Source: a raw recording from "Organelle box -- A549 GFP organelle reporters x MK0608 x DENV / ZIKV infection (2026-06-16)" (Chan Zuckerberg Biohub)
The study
Live human lung adenocarcinoma A549 cells carry one GFP organelle marker and one mCherry virus reporter per well. They are left uninfected or infected with dengue or Zika virus, with MK-0608, an inhibitor of viral genome replication, or its solvent DMSO, and imaged on a spinning-disk confocal.

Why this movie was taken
It is one field of uninfected well B3 with 30 µM MK-0608, a no-virus drug condition to compare with uninfected DMSO and dengue-infected wells. Top left: GFP-G3BP1, a stress granule marker. Top right: label-free phase, one plane. Bottom left: mCherry pAL40, a dengue infection sensor; from general knowledge, such sensors are anchored in the endoplasmic reticulum and move into the nucleus when cut by viral protease. Bottom right: merge, GFP green, mCherry magenta. Four frames at 0, 6, 12 and 18 h after the first; 0.353 µm per pixel. GFP is a maximum projection that may not span the whole cell depth. Gamma is 0.7, contrast is fixed and bright parts can saturate. Bleaching, drift and focus are uncorrected; cells can move, divide or detach unseen between frames. Fields of one well may overlap.

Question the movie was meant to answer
Without virus but with MK-0608, how do G3BP1 distribution, the sensor signal and the cells look over 18 h, and do they change?

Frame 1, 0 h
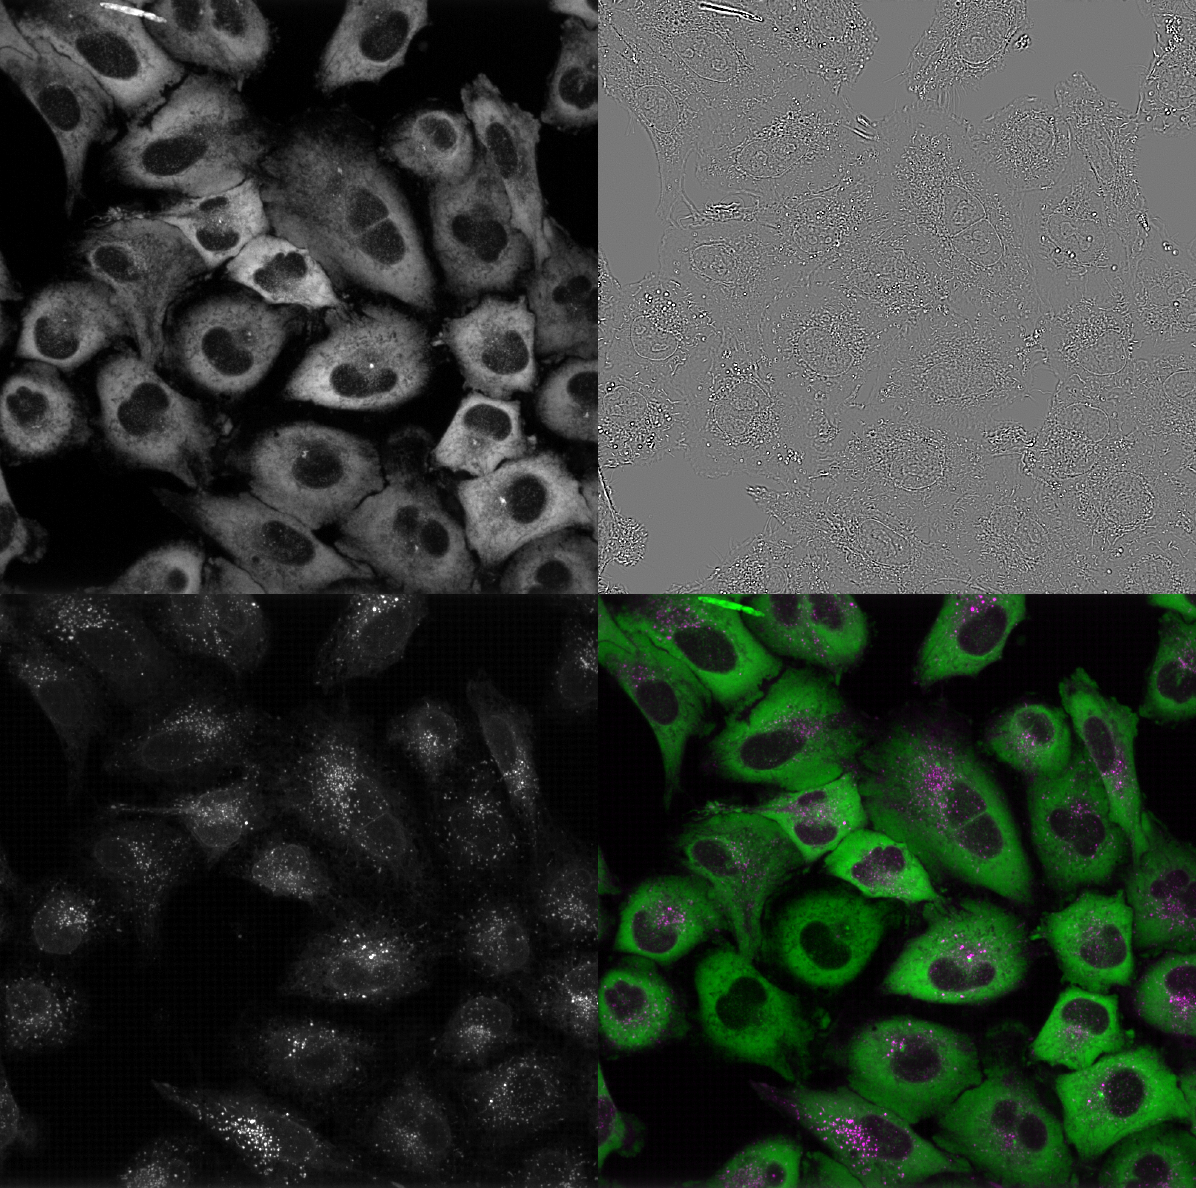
These A549 lung carcinoma cells have no virus to fight, so the drug's own effects can be examined. G3BP1 is an RNA-binding protein that normally stays dispersed in the cytosol. When stress blocks translation initiation and releases mRNA from ribosomes, it can condense with that RNA into stress granules. MK-0608 is a nucleoside analogue aimed at the viral polymerase; the test is whether it disturbs host cells or the sensor by itself.

At the start, the cells show no widespread stress granule response: G3BP1 fills the cytoplasm evenly and is largely excluded from nuclei. Roughly half the cells hold a small bright juxtanuclear spot, usually one each, too few per cell for a typical response and of uncertain identity. Expression varies between cells.

The sensor forms perinuclear puncta over a faint haze, with dim nuclear outlines in some cells, as expected for an ER-anchored protein. The puncta are probably mCherry persisting in lysosomes, where it resists acid quenching (PMC3931630). Most nuclei are not enriched; the weak signal over some could come from overlying ER. Two neighbouring cells with normal G3BP1 have almost no sensor, so they could not report protease.

The cells are flat and well spread, and many nuclei are lobed. At least three cells show paired nuclear profiles, most clearly one large binucleate cell. How long they have already been exposed to drug is not given.

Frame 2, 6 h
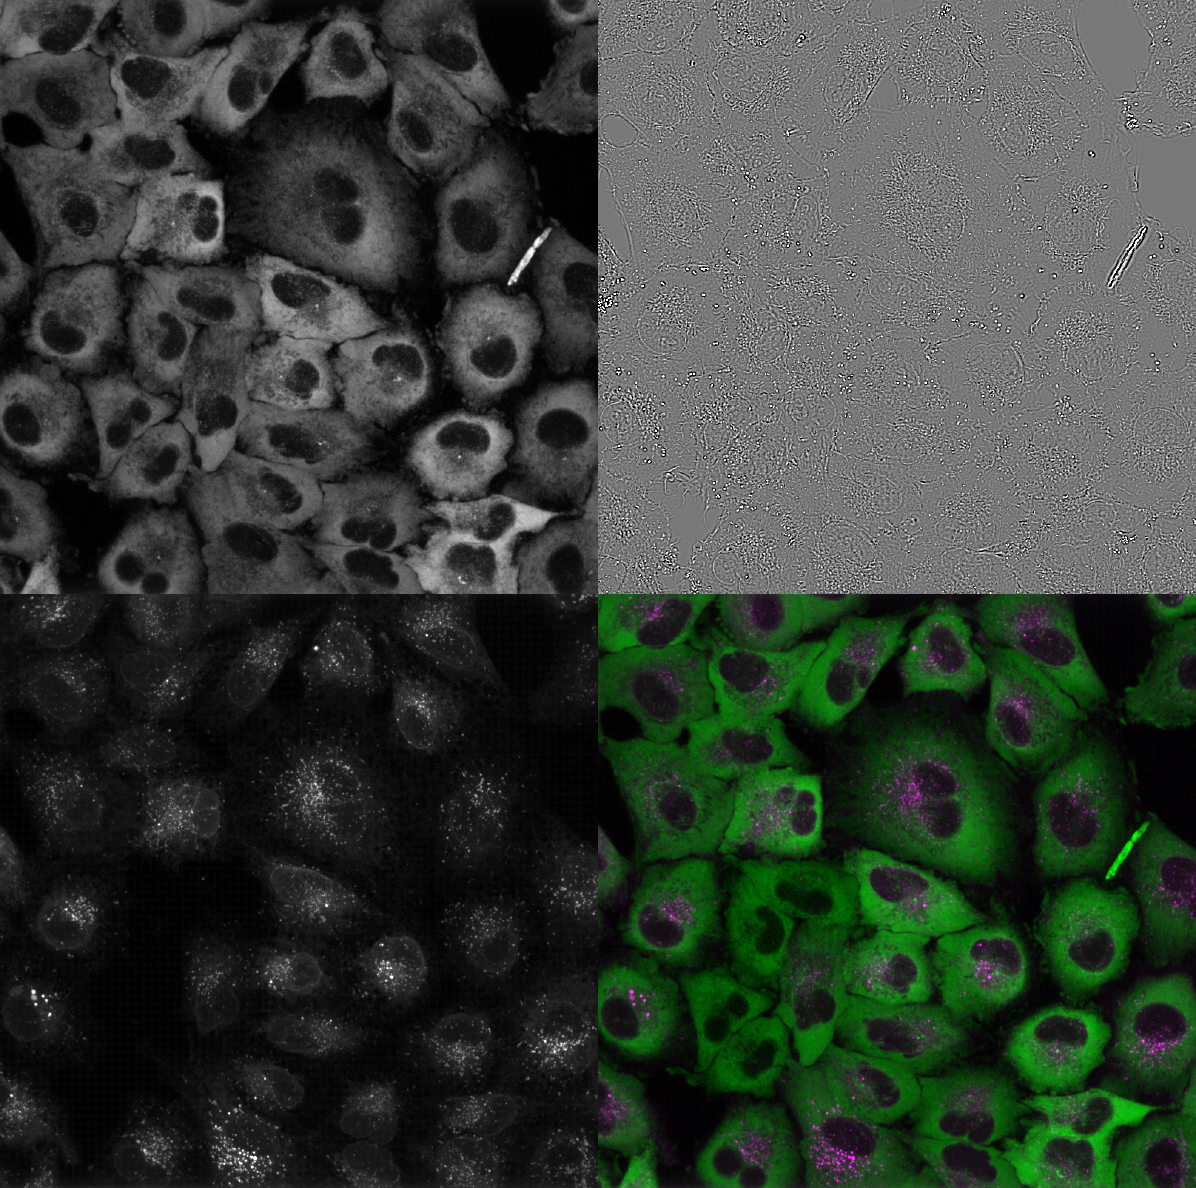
The A549 cells keep growing under MK-0608 and have probably divided: the field goes from roughly 30 cells to about 40, and neighbours now meet along borders where there were gaps. The two adjacent cells lacking sensor offer a natural lineage mark. Four sensor-poor cells now lie in the same area, as expected if each divided once, although no mitosis was caught and immigration could contribute. A strongly G3BP1-expressing cell elsewhere has likewise probably given rise to two touching, equally bright ones. Completed divisions would argue against a strong block of host proliferation by this nucleoside analogue.

G3BP1 remains diffuse in the cytoplasm and largely excluded from nuclei. Small juxtanuclear spots persist in a minority of cells, without a widespread stress granule response.

The sensor still forms perinuclear puncta and faint nuclear outlines, with no clear nuclear accumulation, so there is no sign of cleavage. The large binucleate cell has spread into a broad, thin sheet, its puncta clustered beside the paired nuclei, probably where microtubules gather late endosomes and lysosomes.

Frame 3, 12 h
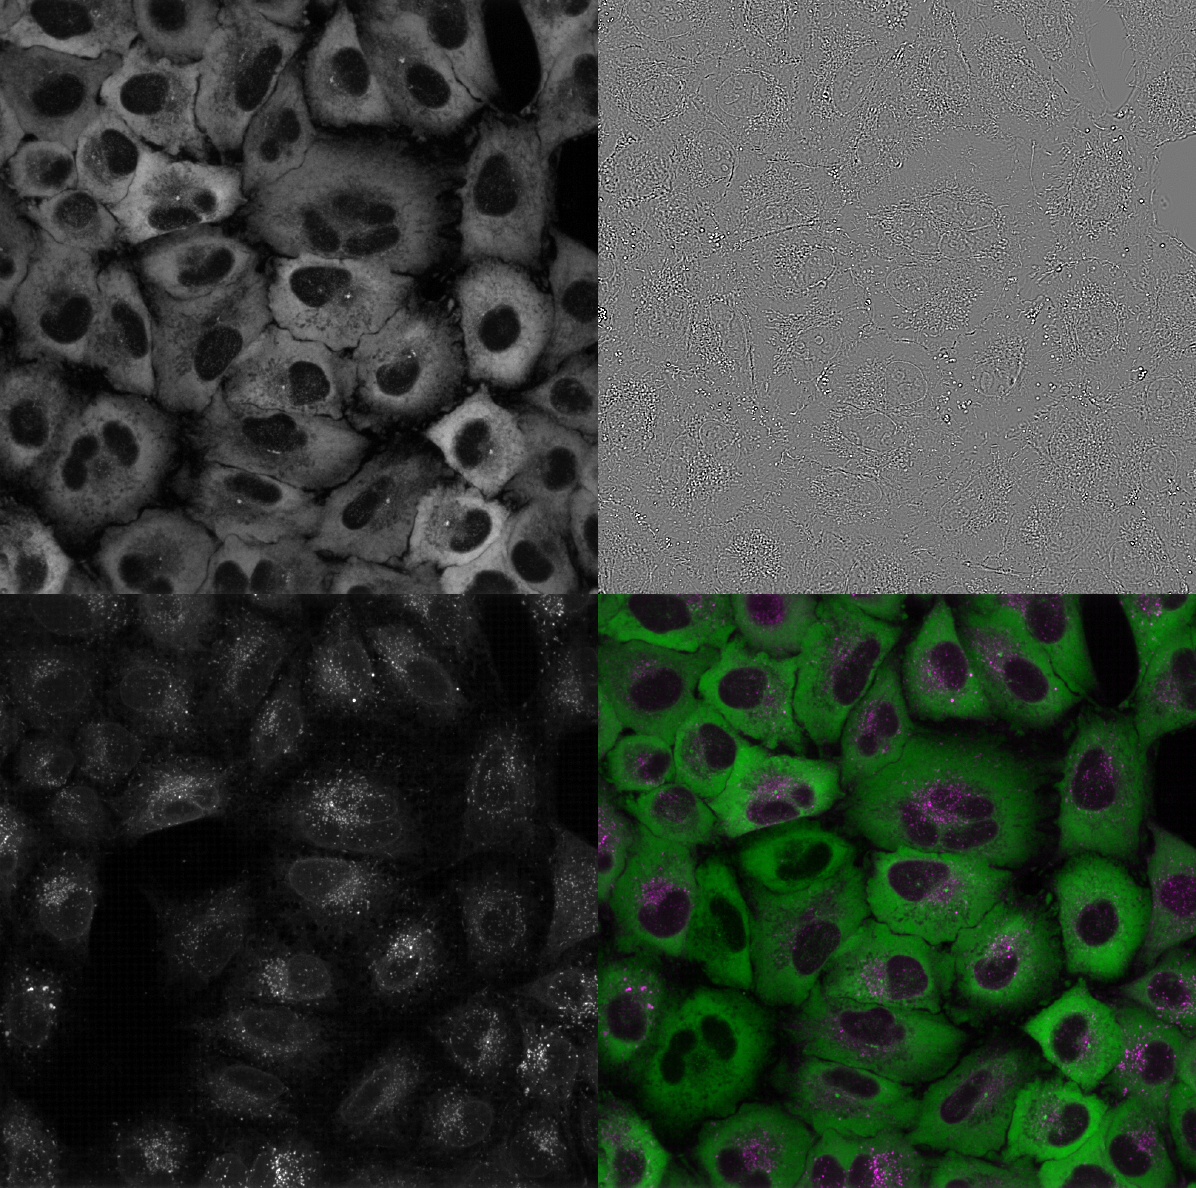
Some A549 cells under MK-0608 appear to carry nuclear division further than cell division. Two neighbouring sensor-poor cells at 6 h are replaced by one broad sensor-poor cell with a lobed nucleus beside an oval one, matching the nuclei of that pair. They were probably sisters that rejoined when their cleavage regressed, though fusion, or one leaving and another dividing, could also explain it. This qualifies my earlier reading: at least one of those divisions may not have been final. The large cell had two nuclei at 6 h and now shows three within one cytoplasm, one of them lobed, and the sensor faintly outlines each. Mitosis without cytokinesis, perhaps multipolar, could add a nucleus, as could fusion with a neighbour or fragmentation of a nucleus. The drug need not be to blame: multinucleation was present at the start, and uninfected DMSO fields also contain cells with three or more nuclei.

Elsewhere, small neighbouring cells look like recent daughters, so proliferation probably continues.

G3BP1 stays diffuse. Its spots, often single beside the nucleus, might mark the centrosomal region, unlike scattered stress granules. The sensor still shows puncta and nuclear outlines, without clear nuclear accumulation.

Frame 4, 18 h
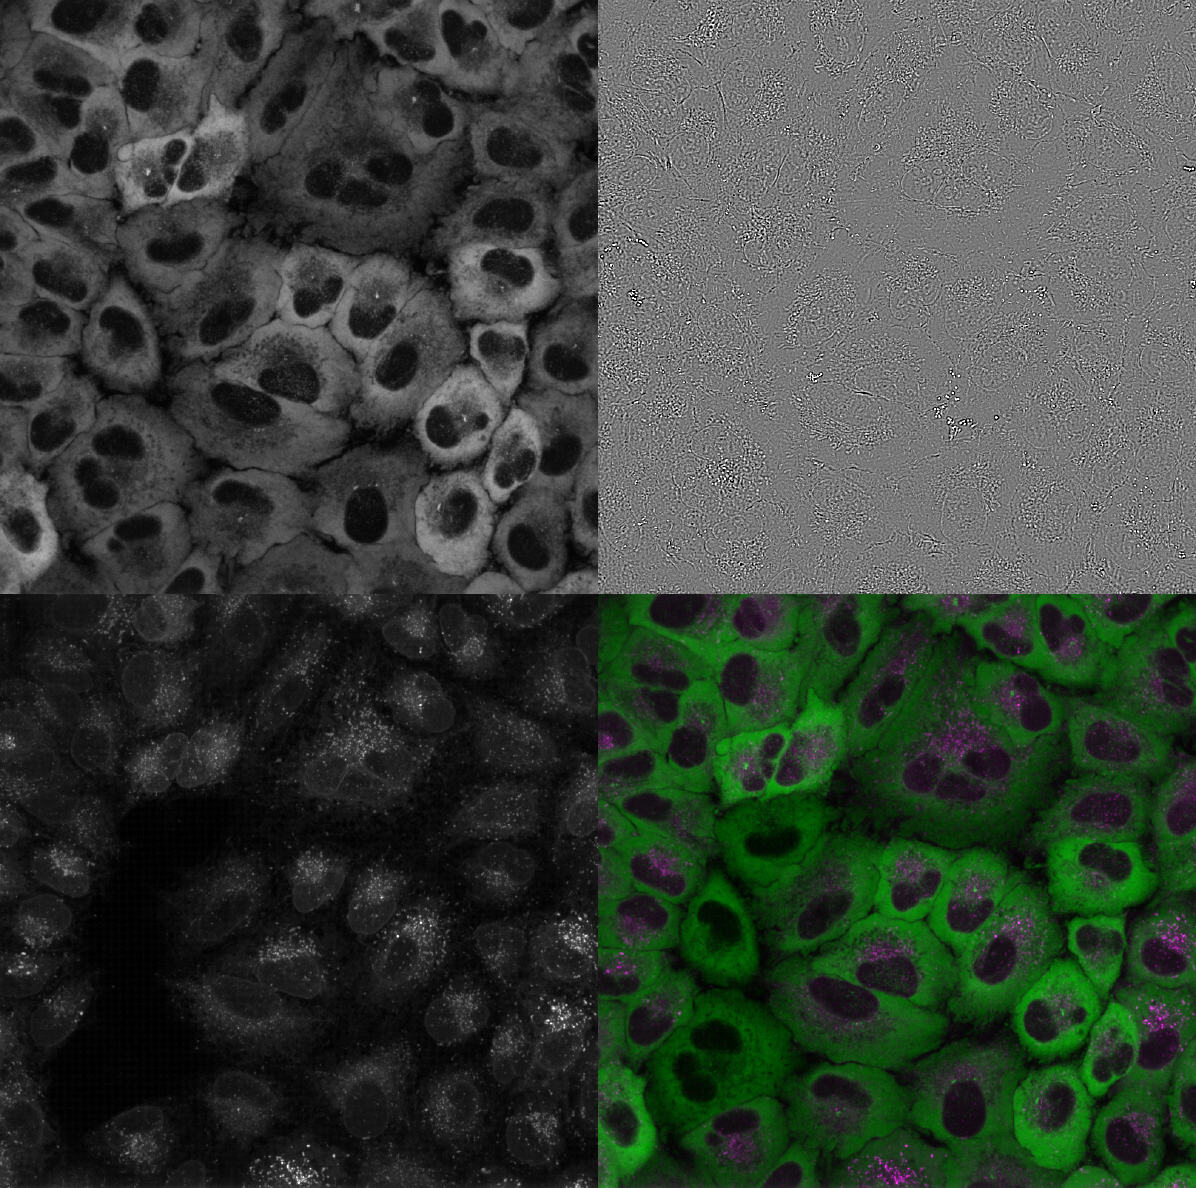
The A549 cells are still proliferating after another 6 h with MK-0608: about 45 cells have become about 55, and the cell-free gaps have closed. A brightly G3BP1-expressing cell below the large multinucleate one is replaced by two smaller, similarly bright neighbours, probably its daughters. A bright cell with two nuclear profiles likewise gives way to an adjoining pair. Several nuclei are lobed or have a small satellite that could be a micronucleus, so chromosome segregation may be imperfect, whether from the drug or this line's baseline.

The sensor-poor cell with paired nuclei remains a single cell, favouring stable failed cytokinesis or fusion. The giant cell still holds three nuclei, each ringed by sensor at its envelope. Its rise from two has therefore lasted, which makes a passing change in nuclear shape less likely, but failed cytokinesis, fusion and nuclear fragmentation remain open.

G3BP1 remains diffuse. Both putative daughters below the giant cell carry a juxtanuclear spot, compatible with a centrosomal site but not proof of one. The sensor stays punctate and perinuclear: its signal over nuclei is still slightly below that around them, so cleavage has not visibly begun. Over 18 h, no obvious toxicity, stress granule response or sensor activation appears; subtler drug effects would need matched counts against DMSO.

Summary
Uninfected A549 cells keep G3BP1 free in the cytosol while translation is not broadly blocked, and without viral protease their sensor should stay tethered to the ER. Over 18 h under MK-0608, both conditions appear to hold. At 0 h, about 30 well-spread cells show diffuse G3BP1 that is largely excluded from nuclei. The sensor lies in perinuclear puncta, probably lysosomal mCherry, with faint nuclear outlines. By 6 h about 40 cells occupy the field, and two sensor-poor cells have become four in the same area, consistent with division. By 12 h two of these four are replaced by one cell with paired nuclei, through regressed cleavage, fusion or cell turnover, and it remains single at 18 h. A giant cell goes from two nuclei at 0 and 6 h to three at 12 and 18 h, without dividing. By 18 h a bright cell and a cell with paired nuclear profiles have each probably given rise to two, the field holds about 55 cells, and the gaps have closed. No mitosis was caught.

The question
The movie answers the descriptive question fairly clearly, but the question of drug effects only partly. G3BP1 stays diffuse and cytoplasmic at 0, 6, 12 and 18 h, with isolated juxtanuclear spots and no widespread stress granule response. The sensor stays punctate and perinuclear, its median signal over nuclei about 0.8 to 0.9 of that around them. Two uninfected DMSO fields look alike: diffuse G3BP1, juxtanuclear spots, multinucleate cells and a similar filling of gaps. Dengue-infected DMSO fields show what a response looks like: by 18 h the sensor fills most nuclei, about twelve times the surrounding signal in one field, and G3BP1 forms scattered granules in a minority of cells. Cells under MK-0608 remain attached and become denser, mostly between 0 and 6 h and again by 18 h, with no obvious toxicity. Typical G3BP1 brightness falls by about 15% and the brightest sensor puncta by about 20%, but another field of the same well shows neither loss, so this is not evidence of a drug effect. Brief stress or death between frames could be missed. A few fields cannot show whether multinucleation or growth rate differs modestly from DMSO. Sensor-poor cells cannot report cleavage.

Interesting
First, the absence of sensor appears to persist within a local group of cells, from two at 0 h to four at 6 h and three at 12 and 18 h. This could reflect inherited silencing or cells that never carried the reporter. Confidence is moderate. Sorting and cloning these cells, then measuring reporter DNA and RNA, would separate the two.

Second, nuclear and cell division seem loosely coupled. The giant cell gains a nucleus without dividing, while a bright cell with paired or lobed nuclear profiles through 12 h seems to become two cells by 18 h, one with several profiles. A cell with an abnormal nucleus may still divide and missegregate chromosomes. Confidence is high that the giant cell gained a nucleus, and low to moderate for the mechanisms. Multinucleate cells in the DMSO fields suggest a baseline trait. Imaging labelled histone and membrane every few minutes, with and without drug, would test this and the apparent rejoining of sensor-poor sisters.

Third, many cells, about half at 0 h, carry a G3BP1 spot beside the nucleus, including both putative daughters below the giant cell at 18 h. Similar spots occur without drug, and they do not coincide with the sensor puncta beyond chance. They might mark the centrosome or a small RNA–protein condensate; fluorescent material in a compartment without sensor is not excluded. Confidence in the spots is high, in their identity low. Co-staining for pericentrin, TIA1, poly(A) RNA and LAMP1 would identify them.

